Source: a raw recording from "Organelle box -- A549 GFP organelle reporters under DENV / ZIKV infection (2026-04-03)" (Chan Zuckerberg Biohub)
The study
Live A549 human lung adenocarcinoma cells, each well carrying one GFP-tagged organelle marker, were imaged in 3D every 6 h on a spinning-disk confocal, either uninfected (two wells) or infected with Dengue or Zika virus. The collection allows organelle markers and cell shape to be compared across conditions. With this marker there are 17 uninfected fields (wells A6, B6), 9 Dengue (C6) and 9 Zika (D6).

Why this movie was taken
It is one uninfected control field from well A6, not chosen for what it shows. Two grey panels show the same field. Left: GFP-tagged MAP1LC3B, a marker for autophagosomes, as a maximum projection that may not span the whole cell depth; gamma 0.7, fixed contrast, brightest parts can saturate. Right: label-free phase, one plane. There is no nuclear, membrane or infection channel. Scale 0.352 µm per pixel. Only 4 frames, at 0, 6, 12 and 18 h after the first, so cells can move, divide or detach unseen between frames. Bleaching, drift and focus are uncorrected. Fields of one well may overlap and are not independent replicates.

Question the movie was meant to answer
Without virus, how do the MAP1LC3B signal, its distribution in cells, and cell number and shape compare over 18 h, as a reference for the infected wells?

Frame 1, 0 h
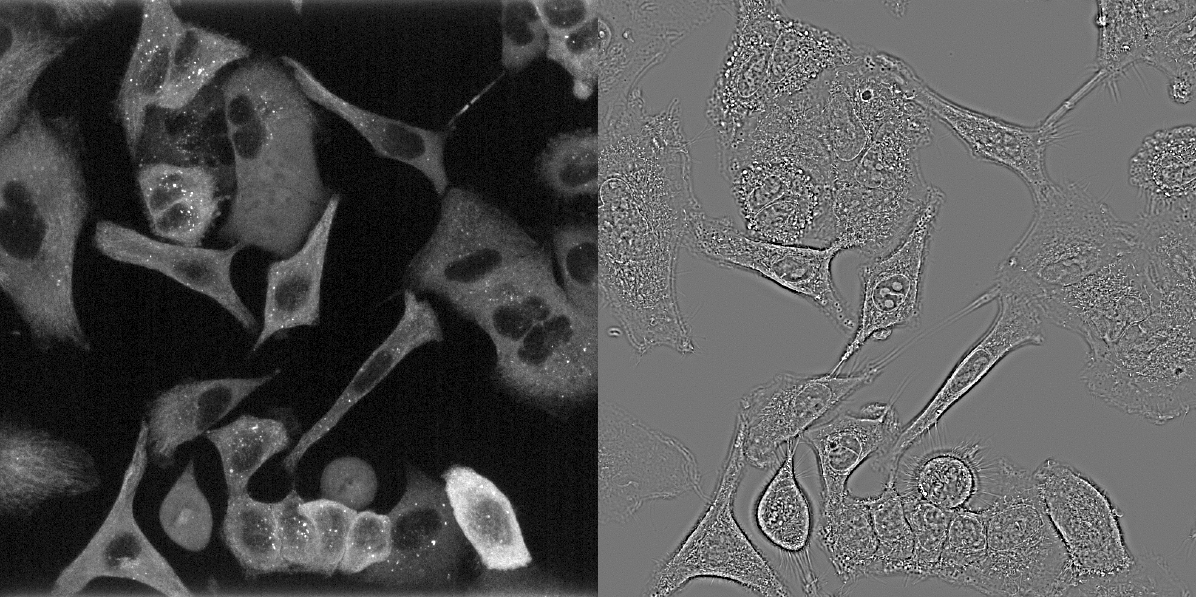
These are A549 lung carcinoma cells carrying GFP-tagged LC3B, a ubiquitin-like protein that cycles between a soluble cytosolic form and a lipid-linked form on autophagosome membranes. Autophagosomes enclose cytoplasm and fuse with lysosomes, so puncta reflect the balance between formation and clearance; one frame cannot give flux. Dengue and Zika are known to remodel this pathway, and this uninfected field supplies the baseline.

At the start, most LC3B is diffuse in the cytoplasm and weaker in the nuclei, with sparse puncta that fit basal autophagy. Cells differ widely: a compact row of contacting cells and a group of granular cells carry many puncta, and broad flat cells carry few. Two smooth neighbouring cells in the upper centre have essentially none and barely exclude LC3B from their nuclei. One elongated, angular cell is far brighter throughout, probably from higher expression. A fibrous texture in some flat cells suggests LC3B along microtubules, which it is known to bind.

The culture is subconfluent, with elongated, probably migratory cells among spread ones, some with several or lobed nuclei. One rounded cell tethered by retraction fibres, with no dark nucleus, is probably in mitosis. A teardrop-shaped neighbour also lacks a dark nucleus and has a brighter central patch, possibly a spindle, though detachment or early death could also round cells.

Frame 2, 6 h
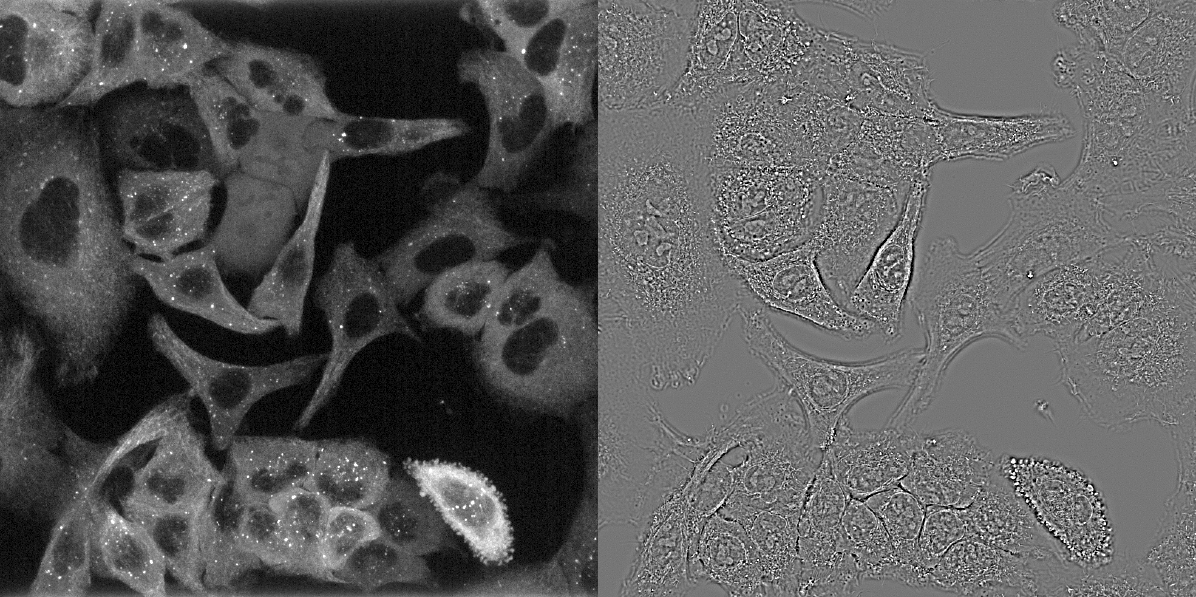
Over these 6 h the culture has stayed adherent and motile: elongated cells have moved and changed shape, cells now cover about two thirds of the field instead of half, and the lower group has become a more crowded patch. Both rounded cells are gone, and flat, interphase-looking cells with dark nuclei now lie near their former positions, including two adjacent ones above the compact row. This favours mitosis followed by respreading over death, but migration or detachment during the unseen interval could also explain it.

LC3B puncta stand out in particular cells, notably those two above the row and a polarised cell that had only small, faint spots. In the field as a whole, puncta per cell area are unchanged (about 17 bright ones per 1000 µm² at both times), so autophagosome balance has probably shifted cell by cell, through more formation or slower clearance, rather than across the culture. Diffuse LC3B still dominates, and a fibrous pattern persists in stretched processes.

The very bright cell now has a margin studded with LC3B-filled knobs, also granular in phase, while its body stays about 44 by 20 µm. Distinct LC3B puncta lie over its nucleus. It is probably blebbing, possibly under stress, but it has not retracted and remains attached.

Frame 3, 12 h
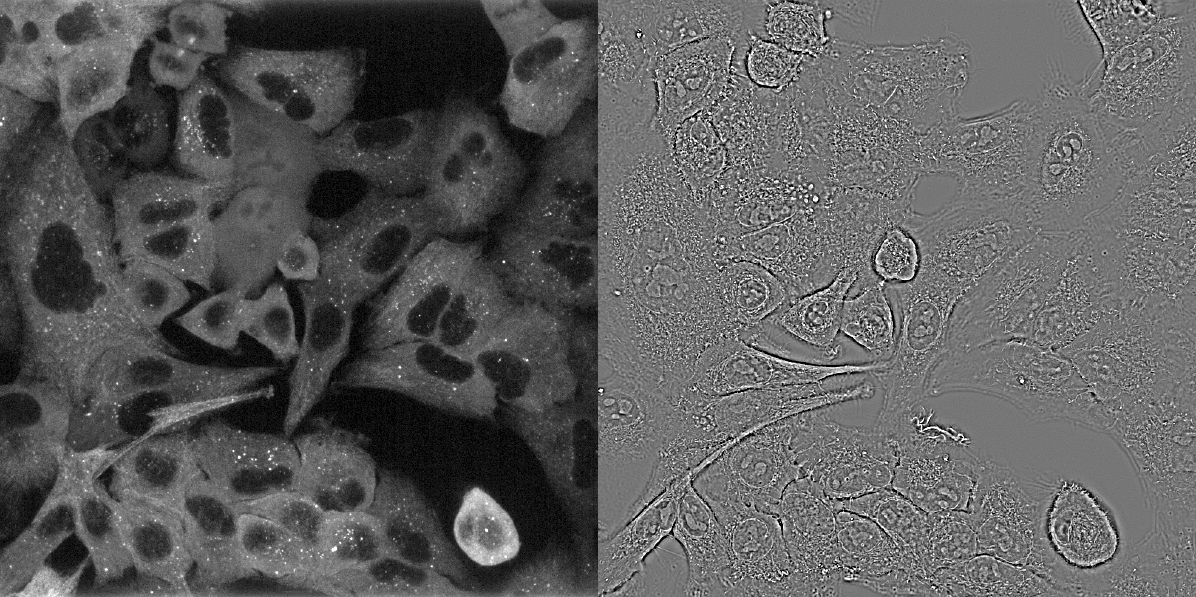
The culture is dividing and filling its gaps, as expected of healthy, unconfluent A549 cells. The clearest sign is a pair of small, compact cells at the upper edge of the sheet: a bright LC3B spot sits on each side of their shared boundary, facing its partner. This is probably LC3B on the microtubules flanking a midbody, so these look like daughters in late cytokinesis, though puncta at the contact could mimic it. Two other compact cells with small nuclei sit side by side in the central gap, and may be slightly older daughters respreading or incoming neighbours. Cells to the right have spread broadly, closing much of the open space.

LC3B remains mostly diffuse. Puncta hug the nucleus in an upper cell with a lobed nucleus and cluster near it in one cell of the lower patch, while that cell's neighbour has few. Puncta per cell area across the field have not risen, so the prominence in some cells at 6 h was probably cell-to-cell fluctuation. In two smooth central cells, LC3B is nearly uniform across nucleus and cytoplasm with almost no puncta, as in the earlier frames, suggesting a stable nuclear pool or GFP cleaved from LC3B.

The bright cell has rounded, its body shrinking from about 670 to 380 µm² in outline, and lost its knobs, but it keeps its LC3B, so its membrane has probably not ruptured. Blebs elsewhere retract within 1–2 minutes (PMC4632591), so one bleb-free frame cannot show that blebbing has ended; its fate is still open.

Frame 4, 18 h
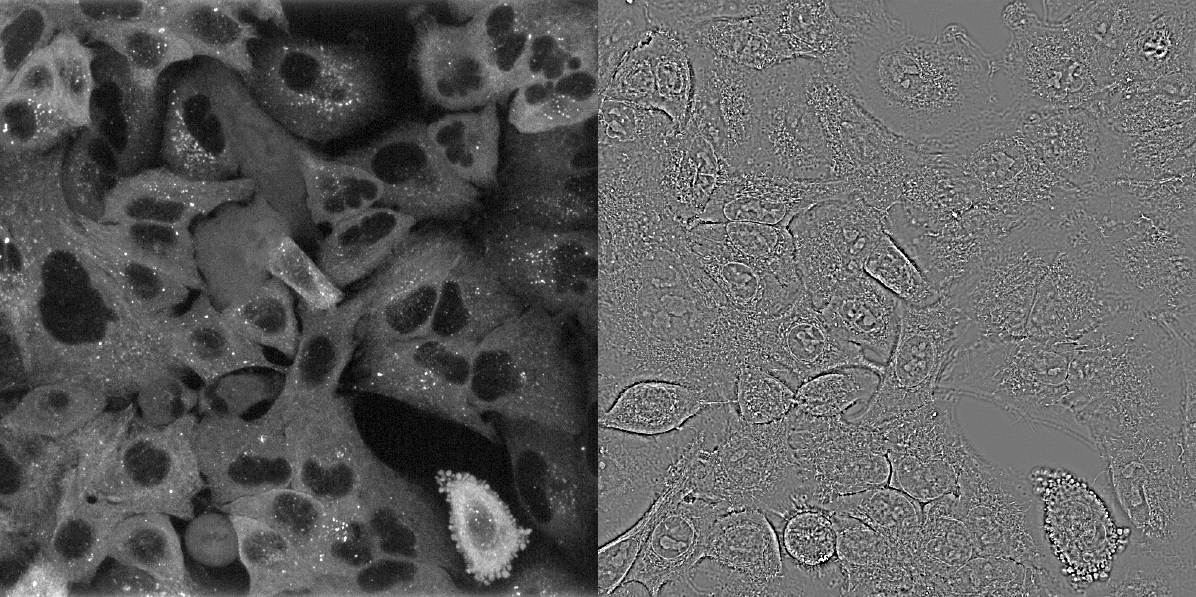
The culture is closing into a sheet, covering about 85% of the field, while cells keep dividing. The small pair in the central gap has spread into it and its LC3B puncta are brighter, as expected if these are daughters resuming interphase autophagy, since mitosis is known to suppress autophagosome formation (PMC7138195). In the lower patch, a cell has rounded up with no dark nucleus and smooth LC3B; a faint bar of LC3B exclusion crosses its middle, probably a metaphase plate. Two compact cells above it touch at a narrow point and show no clear dark nucleus, so they may be new daughters, although their division was not seen.

Puncta have become more numerous in a large upper cell and in one near the right edge, spreading through the cytoplasm around the nucleus rather than tightening against it. The lobed-nucleus cell keeps the perinuclear cluster it had at 12 h, probably where lysosomes lie. Formation and clearance remain inseparable, and diffuse LC3B still dominates. The smooth central cells stay nearly free of puncta, so these differences between cells last for hours.

The very bright cell has elongated again and carries knobs, so its rounding was not a final collapse and blebbing either recurred or never stopped. It retains LC3B and has not visibly lysed, so stress or slow death remains possible.

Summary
LC3B cycles between a soluble pool and lipid-linked autophagosome membranes, so puncta report the balance between autophagosome formation and clearance. In this uninfected culture, diffuse LC3B dominates from 0 to 18 h and most cells have dark nuclei. Puncta vary widely between cells: they are prominent in some cells at 6 h, hug the nucleus of a lobed-nucleus cell at 12 and 18 h, probably where lysosomes lie, and become more numerous in a few upper and right-hand cells at 18 h without moving closer to the nucleus.

The A549 cells also migrate, spread and probably divide. Two rounded cells at 0 h are gone by 6 h, with flat cells near their places. At 12 h one small pair has facing LC3B spots across its boundary, probably flanking a midbody, and at 18 h a rounded cell with a central bar of LC3B exclusion is probably in metaphase. By then the scattered culture has become a nearly closed sheet. One highly expressing cell is knobbed at 6 h, rounded at 12 h and knobbed again at 18 h, without visible lysis, so its fate is unresolved.

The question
The movie answers this partly. All four frames show mostly diffuse LC3B with variable puncta and no culture-wide rise: leaving out the one very bright cell, bright puncta number about 17, 17, 14 and 16 per 1000 µm² of cell area at 0, 6, 12 and 18 h, and mean signal per cell area changes by only a few per cent. Total puncta rise because cell cover grows from 50% to 85%. Cell number rises from roughly 35 to about 55 by eye, combining division with migration across the field edges. Isolated elongated cells give way to spread, contacting cells, so infected wells should be matched for time and crowding. Three other uninfected fields also fill in (to 77–86%) without a sustained rise in puncta density. Focus, bleaching and projection depth could still affect these values. Flux cannot be read, and no viral effect is shown here.

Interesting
1. Two smooth central cells have almost no LC3B puncta and little nuclear exclusion at all four times, whereas typical nuclei are far dimmer than their cytoplasm. They may lipidate LC3B poorly or contain free GFP cleaved from it; in COS-7 cells, GFP alone spreads evenly and a lipidation-deficient GFP-LC3 still enters the nucleus (PMC2843706). I am confident of the pattern, not the cause. Sorting such cells, blotting for GFP and LC3-II, and adding bafilomycin would separate these.

2. The brightest cell's knobs fill with LC3B at 6 and 18 h but are absent at 12 h, when its outline shrinks by over 40% before widening again. Recurrent blebbing could reflect cortical contraction, expression stress or slow death. The shape changes are clear, the link to expression is weak. Imaging every few seconds to minutes with annexin V, a caspase reporter and a permeability dye would test this, alongside a GFP-only control.

3. Several large cells have lobed or multiple nuclei, for example at 0 and 18 h. They could be polyploid after failed cytokinesis, though lobing alone could look similar; I am moderately sure. DNA and membrane labels would test ploidy, and whether it explains some variation in LC3B puncta.

